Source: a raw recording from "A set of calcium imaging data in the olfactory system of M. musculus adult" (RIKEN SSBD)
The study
Two-photon GCaMP imaging in living adult mice of sensory neuron cell bodies in the nose, their axon terminals in olfactory bulb glomeruli, and mitral/tufted cells, comparing activity during nasal airflow and during odors.

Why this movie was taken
It is one of a series of repeated trials at different airflow rates (50, 200 and 300 are listed for this field, posterior2). This is rate 50 (probably mL/min), trial 3. GCaMP (variant not recorded) reports calcium in olfactory sensory neuron axon terminals in glomeruli. Both panels show the same 509 x 509 µm field, 1.99 µm per pixel. Left: fluorescence, gray. Right: change from the 0-9 s mean (black none, red +12%, yellow +32%, white +60% or more, blue -10%, cyan -20%), blurred by 4 µm. 104 frames, 0.429 s apart, 0.0 to 44.2 s, each a 3-frame running mean. Stimulus times are not recorded; onset near 13 s is inferred from sampled trials of the series, and the end is unknown. Motion and bleaching are uncorrected, detector offset is not subtracted, and single sniffs cannot be resolved; fast flicker or banding may be aliasing.

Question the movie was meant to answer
Does calcium in sensory axon terminals change with nasal airflow at this rate, and if so, where and when?

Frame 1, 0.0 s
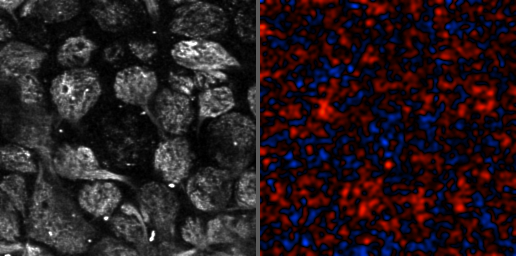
Each rounded patch here is a glomerulus, a ball of neuropil where olfactory sensory axons end on the dendrites of mitral, tufted and periglomerular cells. From other work, the axons entering one glomerulus come from neurons in the nose that express the same odorant receptor, so each ball reads out one receptor type. GCaMP shows the axonal part as mottled tangles, with tapering strands that are probably axon bundles entering or passing by. The dark gaps probably hold unlabelled juxtaglomerular cell bodies, glia and vessels. Resting brightness differs widely, and one central glomerulus is barely visible; axon density, sensor expression, depth and resting calcium could all contribute, so brightness alone does not rank activity.

When spikes reach the terminals, calcium enters through voltage-gated channels and triggers glutamate release, which local GABA and dopamine can restrain. Some sensory neurons are known to respond to mechanical force as well as odor, through the same cAMP cascade, so airflow alone might drive selected glomeruli.

For now the terminals are at baseline. The change map shows small rises and falls that mostly ignore glomerular outlines, as expected from noise. The slight excess of rises among the glomeruli below the dim one is too weak to call activity.

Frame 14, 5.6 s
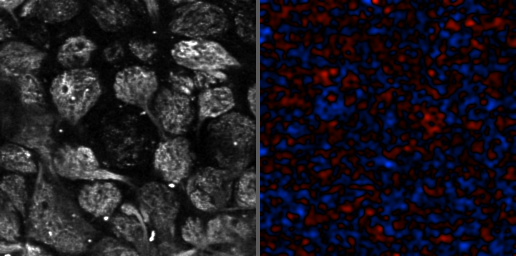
The sensory terminals remain at rest, with no sustained calcium entry confined to a glomerulus. Fluorescence dips by only about 2% across most glomeruli near 2.6 s and is mixed again by 5.6 s. Because so many receptor types are unlikely to fall silent together, a field-wide cause is likelier, such as a slight focus shift or a fluctuation in excitation; the tissue does not move sideways measurably.

The excess of rises below the dim glomerulus fades by 2.6 s and only partly returns at 4.7 s, so it was not lasting activity. The pear-shaped glomerulus with a dark hole goes from slightly above to slightly below its mean, while one to its right, beyond its neighbour, is now faintly up. Spontaneous firing or breathing-driven input could cause such small drifts, but they are no larger than the surrounding flicker. This sets the bar for a response to airflow: a rise that fills a glomerulus and lasts several frames.

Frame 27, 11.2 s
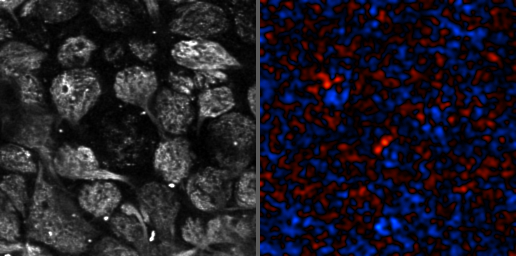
The sensory terminals are still in their resting state, and no glomerulus shows the filled, lasting calcium rise that would mark a response to airflow. The inferred onset has not been reached.

The changes that do last a few frames are small and patchy. By 9.4-11.2 s the pear-shaped glomerulus is slightly up along its upper rim and down inside, and the dim central one pairs a small rise with an adjacent fall. All terminals in a glomerulus normally share one receptor type, so opposite changes side by side more likely reflect a slight tissue or focus shift than split activity. In the dim one, noise is large relative to its weak signal, while the unsubtracted detector offset compresses its true percentages.

The round glomerulus lower down dips at 6.4-7.3 s and largely recovers by 8.6 s. Its neighbour beside the curved axon bundle stays partly low from 6.4 s onward. Less spontaneous firing is possible there, but movement fits as well.

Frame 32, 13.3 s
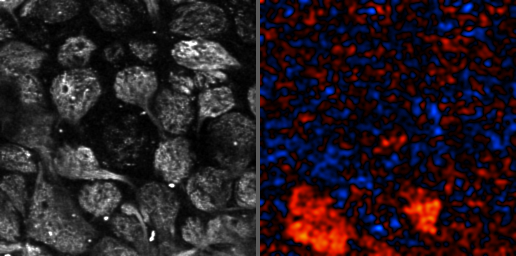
The sensory axon terminals of two glomeruli have begun to take up calcium, the first rise here to meet the bar for a response. The large triangular glomerulus at lower left and the dim, tapering one across the curved axon bundle are both near baseline at 12.9 s. By 13.3 s both are up roughly 10-15%, across most of their outlines. Frame averaging dilutes a sudden rise and blurs its onset by about one frame.

Most neighbouring glomeruli stay flat, though one bordering the triangular glomerulus at the lower edge hints at a rise of about 5%, and the one on the near side of the bundle is still partly low. Whole balls rising with one sign make tissue movement unlikely; probably two receptor-defined populations began firing together, opening calcium channels at their terminals. The timing fits the inferred airflow onset. Mechanical activation is possible, but trace odor in the air would also be receptor-selective.

Neither responder was among the brightest at rest. The dim central glomerulus also rises slightly in one spot, but that remains ambiguous.

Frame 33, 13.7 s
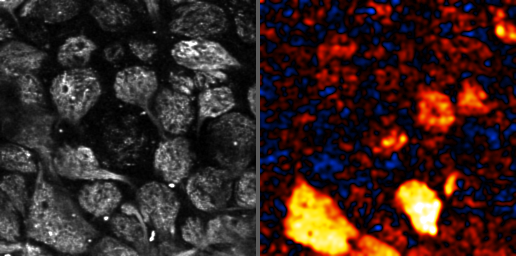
Calcium entry is deepening in the terminals of the first two glomeruli, and more glomeruli are joining. The triangular one climbs to roughly 30-45% and the tapering one to about 60% in its lower half, so firing is probably outpacing calcium clearance, although frame averaging shapes part of this ramp.

A glomerulus bordering the triangular one at the field's lower edge is now up, as are two neighbours at mid-right and one at the upper-right margin, more weakly. These could be slower receptor populations, or weaker ones that only now clear the noise. The brightest elongated glomerulus and the pear-shaped one stay nearly flat, so the input remains selective.

The dim central glomerulus strengthens in the same patch, making real activity likelier, probably in its few well-labelled axons. A crescent beside the tapering responder also rises while the round glomerulus it borders stays flat; it may be the edge of a separate glomerulus or a strand of axons.

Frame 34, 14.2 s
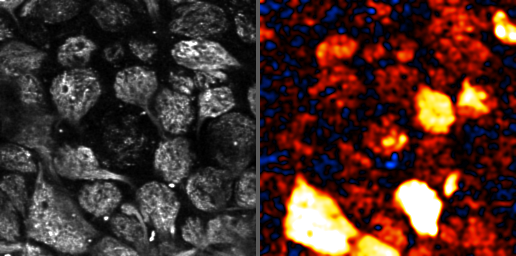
The response is growing in two ways: calcium climbs steeply in the terminals already active, and weaker input is reaching others. The triangular and tapering glomeruli now reach or exceed about 60% almost throughout, at the top of the scale. The lower-edge neighbour and the two at mid-right rise to roughly 30-45%, and the upper-right one passes 60% in part. Relative to its own eventual height, the triangular glomerulus leads, about 0.2 s ahead of the tapering one. The lower-edge and mid-right glomeruli keep pace with the tapering one, so they look later mainly because their rise is smaller. The upper-right one trails by a further 0.2 s at most, which the order in which the field is scanned could produce. Receptor populations here therefore start almost together and differ more in strength than in delay.

The small glomerulus above the pear-shaped one is up about 13%. Fainter rises appear in its small neighbours, the brightest elongated glomerulus and the one beside the curved bundle, which had been low; these need to last before they count.

The dim central glomerulus now shows a weak rise around its two bright spots, supporting real input, although a fall persists at its edge.

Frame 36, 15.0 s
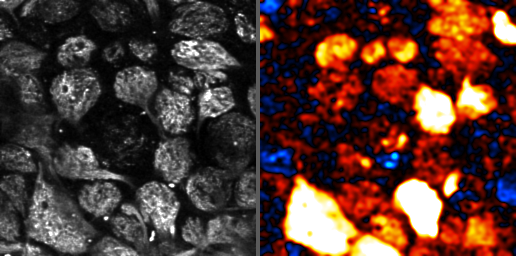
The response is broadening, and terminals are now moving in both directions. In the row above the pear-shaped glomerulus, the middle and rightmost members climb from about 8% to 24-28% and are still steepening. They trail the first responders by about 0.6 s, the first clearly slower populations here. The row's leftmost member, at about 24%, and the large glomerulus near the upper-right corner, at about 20%, rise nearly in step with the early group but less far, so they are weaker rather than slow. The rises beside the curved bundle and in the brightest elongated glomerulus have lasted, so they now count.

The left mid-right glomerulus now reaches about 60% almost throughout, so the scale hides any further climb there.

Calcium falls at the same time in other glomeruli, by about 6-12%, at the left and right margins, the upper-left corner and a small patch at lower left. These falls start about a second after the first rises, and repeat trials at this rate show them in the same places, so suppressed resting firing, directly or through presynaptic inhibition, is likelier than a focus shift. The dim central glomerulus is losing its weak rise, so any real input there was brief.

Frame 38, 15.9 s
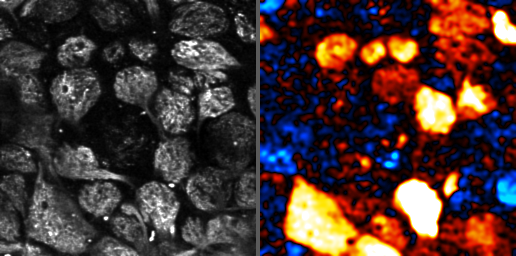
The early responders are passing their peak: calcium is now leaving or being buffered in these terminals faster than it enters. The triangular glomerulus drops furthest, from about 60% to roughly 48%, and its lower-edge neighbour and the mid-right pair also ease. The tapering glomerulus stays above 60%, so any decline there is hidden. The middle and rightmost glomeruli of the row above the pear-shaped one still gain, reaching about 30% and 40%, while the leftmost has begun to fall, so the populations differ in decay as well as onset. Receptor-cell adaptation, presynaptic inhibition by GABA or dopamine, or weaker airflow could all reduce the drive.

The falls deepen to about 11-16% at both margins, the upper-left corner and the lower-left patch, and the hazy tissue above the triangular glomerulus joins them, while the dark gaps stay level. Reduced resting input is therefore the better reading. Odor-evoked decreases below resting activity are known in glomeruli (PMC7335155). The faint rises in the pear-shaped and round glomeruli and the brightest elongated one fade, so their input was brief.

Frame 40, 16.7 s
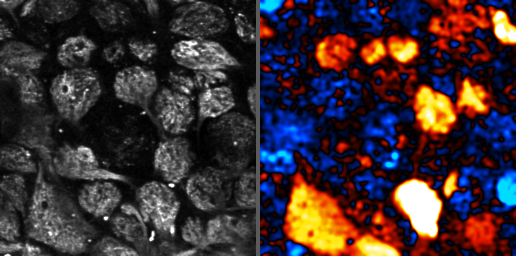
Calcium is falling in most responding terminals, but at rates that onset order does not predict. The triangular glomerulus slides steadily from roughly 48% to about 28%, and its lower-edge neighbour and the mid-right pair also decline, while the tapering glomerulus that rose with it still exceeds 60% throughout. In the row of three, the leftmost drops from about 21% to 12% and the middle one from about 31% to 24%, as the rightmost nearly holds near 37%. Glomeruli probably differ in how long their receptor neurons keep firing or how strongly inhibition restrains their terminals. The gradual fall suggests waning rather than abruptly lost input, though slow unbinding from GCaMP could also stretch it.

The weak responders fade most completely: the brightest elongated glomerulus is near baseline and the one beside the curved bundle is patchy and below 10%, so their responses were brief. The pear-shaped glomerulus now dips a few percent and the round one is back at baseline, as the gaps between glomeruli stay level. The falls at the right margin and upper-left corner reach about 18%, and the hazy tissue about 10%, so suppression deepens in some populations while excitation wanes in others.

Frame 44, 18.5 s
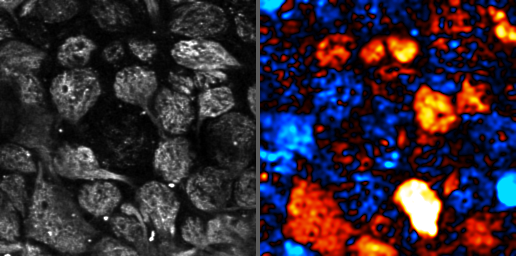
Calcium keeps draining from most active terminals, and the tapering glomerulus remains the outlier. The triangular glomerulus falls steadily from roughly 28% to 13%, staying highest along its left flank. The mid-right pair and the row of three also decline, the row's rightmost member still highest at about 30%, while the large upper-right glomerulus breaks up into near-baseline flicker. The upper-right marginal responder drops more visibly, from mostly above 50% to about 25%. Such smooth, unequal decays fit waning drive plus clearance by pumps and exchangers, with GCaMP unbinding slowing the readout.

The tapering glomerulus still reaches about 60% almost throughout, so its input is probably stronger or longer lasting. The adjoining crescent more than halves meanwhile, which favours a separate axon population over spillover.

The hazy tissue above the triangular glomerulus dims progressively to about -15%, and the pear-shaped and round glomeruli drop to about -5 to -7%. These falls recur in the same places in repeat trials, while several other unresponsive glomeruli stay level, so loss of resting input locked to the stimulus explains them better than a depth shift.

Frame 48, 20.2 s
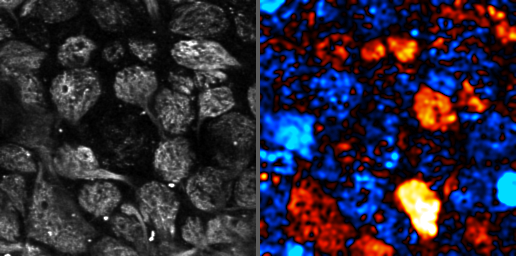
Calcium is now visibly clearing even from the tapering glomerulus. From about 19.3 s its upper half slips below the scale's top, to roughly 40% by 20.2 s, while much of the lower half stays near 60%. That half also led the rise and is not dimmer at rest, so its axons may be more strongly driven. The triangular glomerulus sinks to about 6% and turns patchy. The row's leftmost member breaks up toward baseline, while the middle and right ones persist at about 14-21%, and the mid-right pair keeps fading. The spread in duration therefore holds, as expected if receptor populations differ in adaptation or drive.

The fall at the right margin, at the scale's floor of -20%, evenly fills a glomerular outline. The upper-left corner, the lower-left patch and the hazy tissue stand at about -17%, and the pear-shaped and round glomeruli at about -8%, while other glomeruli change only a few percent. Repeat trials reproduce this pattern, so these terminals have most likely lost part of their resting activity. Receptor inhibition in the nose or GABA and dopamine acting on the terminals (PMC7335155) could each do this; the movie cannot separate them.

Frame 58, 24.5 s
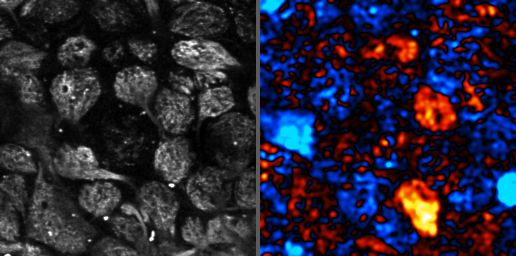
Input to the longest-lasting terminals appears to stop about ten seconds after it began. The tapering glomerulus holds a plateau from about 20.6 to 23.6 s, near 30% in its upper half and 55% in its lower, then loses nearly a third of its signal by 24.5 s, to about 18% and 39%. Such a break means sustained firing until then, followed by clearance. Repeat trials break at the same time, and several responders at higher flow drop together then, so the airflow probably ended near 23.5 s, although no record confirms it.

The triangular glomerulus, which rose with the tapering one, is already at baseline. The left mid-right glomerulus keeps about 13%, as does the row's rightmost member. Persistence therefore probably reflects residual firing or weaker inhibition as well as peak size, since GCaMP unbinding alone should not differ this much.

The right-margin glomerulus, the upper-left corner and the sharply bordered hazy tissue stay low, consistent with suppression lasting as long as the drive. The low streak at the left margin breaks up between 23.6 and 24.5 s, rising from about -7% to -2%, the first fall to reverse.

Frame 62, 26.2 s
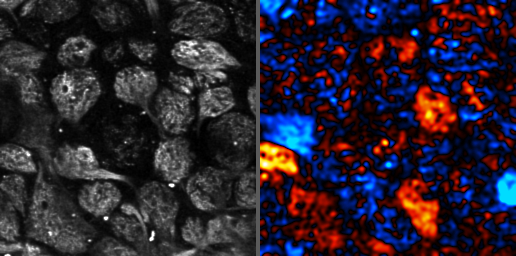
The terminals of a left-margin glomerulus that had been low are now filling with calcium, about 11 s after the first responders. This glomerulus, just below the hazy tissue, leaves its low state near 24 s and goes to about 14% at 25.3 s and 27% by 26.2 s, brightening visibly in the raw fluorescence. It fills its outline and ends sharply against the still-low tissue, so new firing is likelier than drift.

The rise begins just after the tapering glomerulus starts its final clearance and recurs at the same time in every other trial seen at this rate, so a late spontaneous burst or a chance breath is unlikely. A response to the end of airflow, probably a rebound as suppression lifts, fits best, but the stimulus end is itself inferred. Rebound excitation after suppression has been reported in mouse olfactory bulb (PMC13066794), where it may arise beyond the sensory neurons.

The triangular glomerulus edges up to about 4%, still within reach of flicker, and the left mid-right one holds near 15%. The tapering glomerulus keeps clearing, to about 14%, while the hazy tissue becomes slightly less low and the right-margin glomerulus barely changes.

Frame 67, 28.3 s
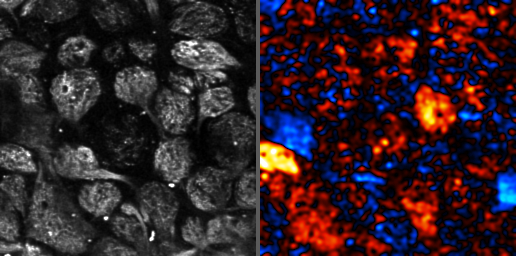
A second phase of input is taking hold in some terminals while others keep clearing calcium. The left-margin glomerulus climbs to about 35% by 27.0-27.5 s and then approaches a plateau near 40%, so entry and clearance probably now balance under continued firing. The left mid-right glomerulus, which had only been holding, rises from roughly 15% to 20%. The triangular one spreads a weak rise over more of its outline, reaching about 8%; repeat trials at this rate show a similar small regain there, which makes a second input likely.

The tapering glomerulus, meanwhile, falls to about 9%, so a field-wide brightening cannot explain the gains, though a small one of about 2% may contribute. Suppression lifts at the same time: the small lower-left patch returns from about -17% to baseline, the pear-shaped and round glomeruli recover, and the hazy tissue and right-margin glomerulus begin to.

The late phase therefore pairs new or renewed firing with release from suppression, as expected after a stimulus ends. The end of airflow is not recorded, so this cause stays inferred, but a chance breath or burst would not recur on the same schedule.

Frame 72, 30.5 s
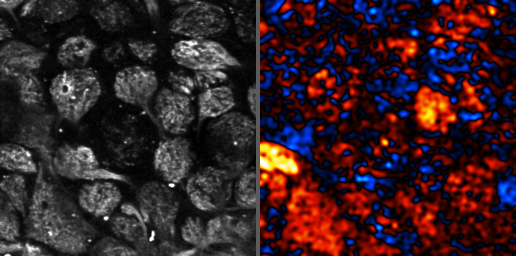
The second phase of input is being sustained rather than growing, except in the triangular glomerulus. The left-margin terminals stay near 37-39% and the left mid-right ones near 18%, roughly flat for about 2 s, so calcium entry and clearance are probably still balanced under continued firing. The triangular glomerulus's weak rise spreads up its narrow part until it fills most of the outline at about 10% by 30.0-30.5 s, strengthening the case for a second input. The tapering glomerulus, by contrast, breaks up to roughly 5% and shows no sign of being driven again.

Several lower glomeruli, including the round one and a large one near the right margin, turn faintly up, by about 5%, while the brightest elongated glomerulus and the stalked one next to the left mid-right responder are 2-3% low. Changes this small are close to flicker and could be weak activity or a slight depth change. The hazy tissue and upper-left corner have nearly recovered and the right-margin glomerulus is about halfway, so resting activity is returning at different rates in the suppressed populations.

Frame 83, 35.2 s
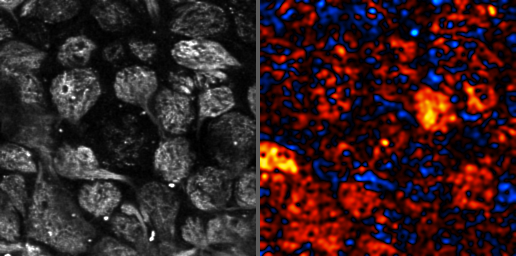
The second phase is starting to wane in its strongest terminals. The left-margin glomerulus holds near 36% until about 32.6 s, then slips to roughly 23% by 35.2 s, as expected if firing eases and clearance gains the upper hand. The left mid-right glomerulus stays at about 16-19%, while its partner to the right regains a ring of signal, averaging about 10%. As both belonged to the early responders, shared re-drive is possible, though the partner's gain is small. The tapering glomerulus has almost cleared.

The triangular glomerulus stops gaining and turns patchier, near 7%, as the round one fills to a similar level. The whole labelled field sits about 3% above its starting level, so part of both gains is shared; the triangular rise is the better supported because repeat trials at this rate show it too. A paired rise and fall along the tapering axon strand marks a slight shift of the tissue, but this has been present since about 19 s and cannot explain the new changes.

The hazy tissue has returned to baseline and the right-margin glomerulus to about -5%, so suppression has largely lifted, more slowly at the margin.

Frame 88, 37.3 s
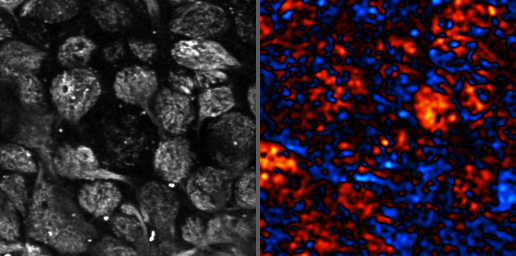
The second phase keeps waning, but unequally, so these terminals probably differ in how long their input lasts. The left-margin glomerulus declines gradually from roughly 23% to 14%, as expected when clearance outpaces reduced calcium entry. The left mid-right one eases less, from about 18% to 13%, and still fills its outline, while its partner's ring weakens. Some firing probably continues in the left mid-right one.

A small fall across the labelled field accompanies this: from about 36.5 s most glomeruli drop by 2-3% together, including the tapering responder, which is now fully cleared. The triangular glomerulus fades to about 2%, so its second input has ended or sunk into the flicker. The round one stays near 4-5% while its surroundings dip, which modestly favors real activity.

The right-margin glomerulus falls again, to about -10%. Its recovery therefore stalls; renewed suppression is possible, but the wider dip contributes.

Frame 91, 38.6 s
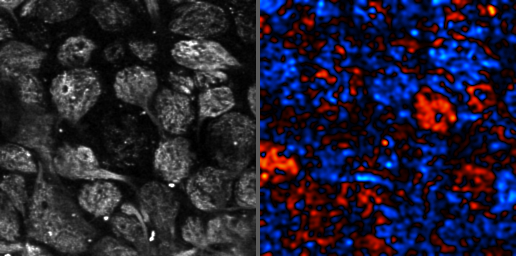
The second phase keeps ebbing in the terminals that carried it, with calcium clearance still ahead of entry. The left-margin glomerulus eases to roughly 12%. The left mid-right one loses its brighter core and settles near 10%, but it still fills most of its outline, so some firing probably continues there.

Around them, the upper part of the field turns low over about a second. The brightest elongated glomerulus and the stalked one next to the left mid-right responder reach about -7 to -8%, and slight gains in the pear-shaped one fade. Both dips follow glomerular outlines, so reduced resting firing is possible. However, the labelled field as a whole drops about 3%, so many receptor types would have to quieten together. Other trials at this rate show no such drop in these two glomeruli at this time, which fits a focus or excitation change peculiar to this trial better. The large lower glomerulus near the right margin keeps only faint patches, averaging about 2%. Part of the two responders' decline is therefore probably shared with the field.

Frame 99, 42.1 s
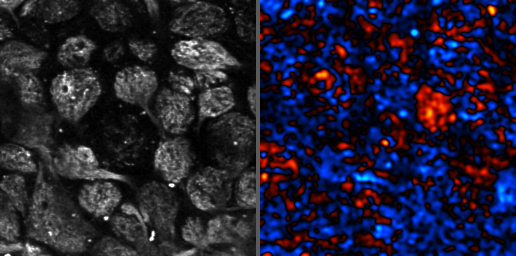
The two populations that carried the second phase are now diverging, so their input is probably controlled separately. The left-margin glomerulus holds near 8% until about 40.8 s, then breaks up into patches averaging about 4%, as its terminals clear most of the remaining calcium. The left mid-right glomerulus instead stays near 10% throughout, inside its outline, while most of the labelled field sits 2-3% below its starting level. It is neither gaining nor fading, so a low level of continued firing is likelier than either renewed drive or drift. Its partner returns to baseline, which weakens the idea of a shared drive.

The large lower glomerulus near the right margin and the round one lose their faint rises as the lower field dips, so those gains were probably mostly shared fluctuation. The brightest elongated glomerulus partly recovers, to about -4%. The right-margin glomerulus stays low, at about -11%.

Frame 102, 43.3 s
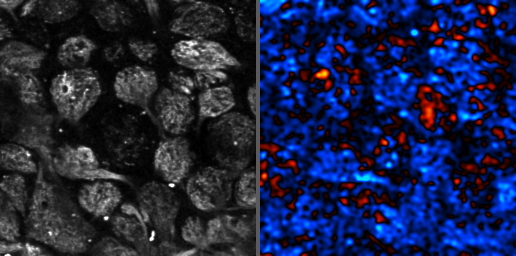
The last clearly active terminals appear to lose calcium, but nearly all of the fall is shared with the field. The left mid-right glomerulus stays filled at about 10% through 42.5 s, then averages about 4% by 43.3 s, leaving a patchy core. Over the same second the stalked glomerulus beside it, the one below it and the labelled field as a whole drop by about 3-4%. So many receptor populations are unlikely to fall silent at once, so a focus or excitation change is the likelier cause.

The left mid-right glomerulus still stands about 10% above its surroundings, only slightly less than before, so weak residual firing there remains plausible. The left-margin glomerulus keeps only scattered weak patches and has nearly cleared. The right-margin one stays low, at about -12%, but stands out less as its surroundings sink.

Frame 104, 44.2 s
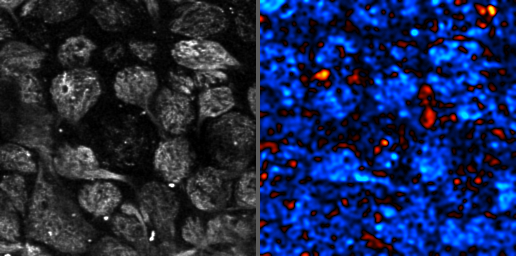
The last clearly active glomerulus shrinks to two patches along one side, but it is sinking with everything else rather than shutting off by itself. Over 0.9 s the labelled field falls to about -8%, and the left mid-right glomerulus, now averaging about 1-2%, keeps its lead of roughly 10% over its surroundings. Its weak residual firing is therefore neither lost nor secure. The left-margin glomerulus has cleared.

The pear-shaped, stalked and brightest elongated glomeruli dip by 6-11%, and axon bundles dim alongside them. Bleaching is an unlikely cause: the same field stood about 3% above its starting level ten seconds ago, and most of this fall came within two seconds. A small focus or excitation change fits better, and repeat trials do not show it.

Overall, calcium rose selectively from about 13.3 s and decayed unevenly, while other terminals fell below rest; from about 24 s those falls reversed, one into a strong late rise. This schedule repeats across trials and fits airflow starting near 13 s and probably ending near 23.5 s, but the stimulus is not recorded, and trace odor in the air is not excluded.

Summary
Olfactory sensory neurons send spikes from the nose to axon terminals in glomeruli, where calcium entry triggers glutamate release. Other work shows that one glomerulus usually collects one receptor type, so GCaMP here reads out input by receptor population. Terminals stayed at baseline until about 12.9 s. At 13.3 s calcium rose in the triangular and tapering glomeruli, passing or nearing 60% by 14.2 s. The triangular one led by about 0.2 s; a lower-edge neighbour and the mid-right pair kept pace with the tapering one, and an upper-right marginal glomerulus followed closely. Only the middle and right members of the row of three were clearly slower, by about 0.6 s, peaking near 16 s at about 30-40%. From about 15 s calcium fell below rest at both margins, the upper-left corner and a lower-left patch, and then in the hazy tissue, reaching -12% to -20%. Most responders were declining by 16-17 s, but the tapering one held a plateau until about 23.6 s and then cleared. Near 24 s the falls began to reverse, and the left-margin glomerulus rose to about 40%, holding until about 32.6 s. By 44.2 s most terminals were slightly below baseline, mainly through a late field-wide dimming that repeat trials lack.

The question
The movie answers this largely. Terminal calcium clearly changes in selected glomeruli near the inferred airflow onset: 12.9 s is flat, 13.3-14.2 s shows steep rises filling whole outlines beside quiet neighbours, and 15.0-20.2 s adds falls confined to other glomeruli. Lateral movement stays within about half a micrometre, and three repeat trials at this rate give the same map of rises and falls on the same schedule, so drift, spontaneous firing and chance breaths cannot explain it. Airflow responses in about half of glomeruli, varying in size between them, are known from earlier work (reviewed in PMC13116878). What remains open is whether the drive is mechanical or trace odor, because no zero-flow or odor-free control is shown. The break near 23.5 s and the late rise fit the end of a flow lasting about 10 s, but that end is inferred. Single trials seen at 200 and 300 keep the triangular and mid-right glomeruli active for longer and weaken the hazy tissue's fall and the left-margin late rise, which suggests rate dependence without proving it.

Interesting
1. The triangular and tapering glomeruli rose almost together, yet the first was at baseline by 24.5 s while the second held a plateau until about 23.6 s. The difference in duration is clear and repeats; its cause, perhaps receptor adaptation or presynaptic inhibition, is a guess. Blocking GABA-B and D2 receptors while repeating the trial would test the inhibition.

2. The left-margin glomerulus dipped, then rose about 11 s after the first responders, at the same time in every trial seen at this rate. An airflow-offset response, probably a rebound, is the best reading. Varying stimulus length while recording flow and breathing would show whether the rise follows offset.

3. The right-margin glomerulus fell to the -20% floor of the scale and recovered only slowly, and several others fell with it. Their recurrence across trials makes suppressed resting input likely. Whether receptors in the nose are inhibited or the terminals are restrained in the bulb is unknown; imaging the cell bodies in the nose would separate these, and silencing the sensory neurons would show how much resting signal firing supplies.

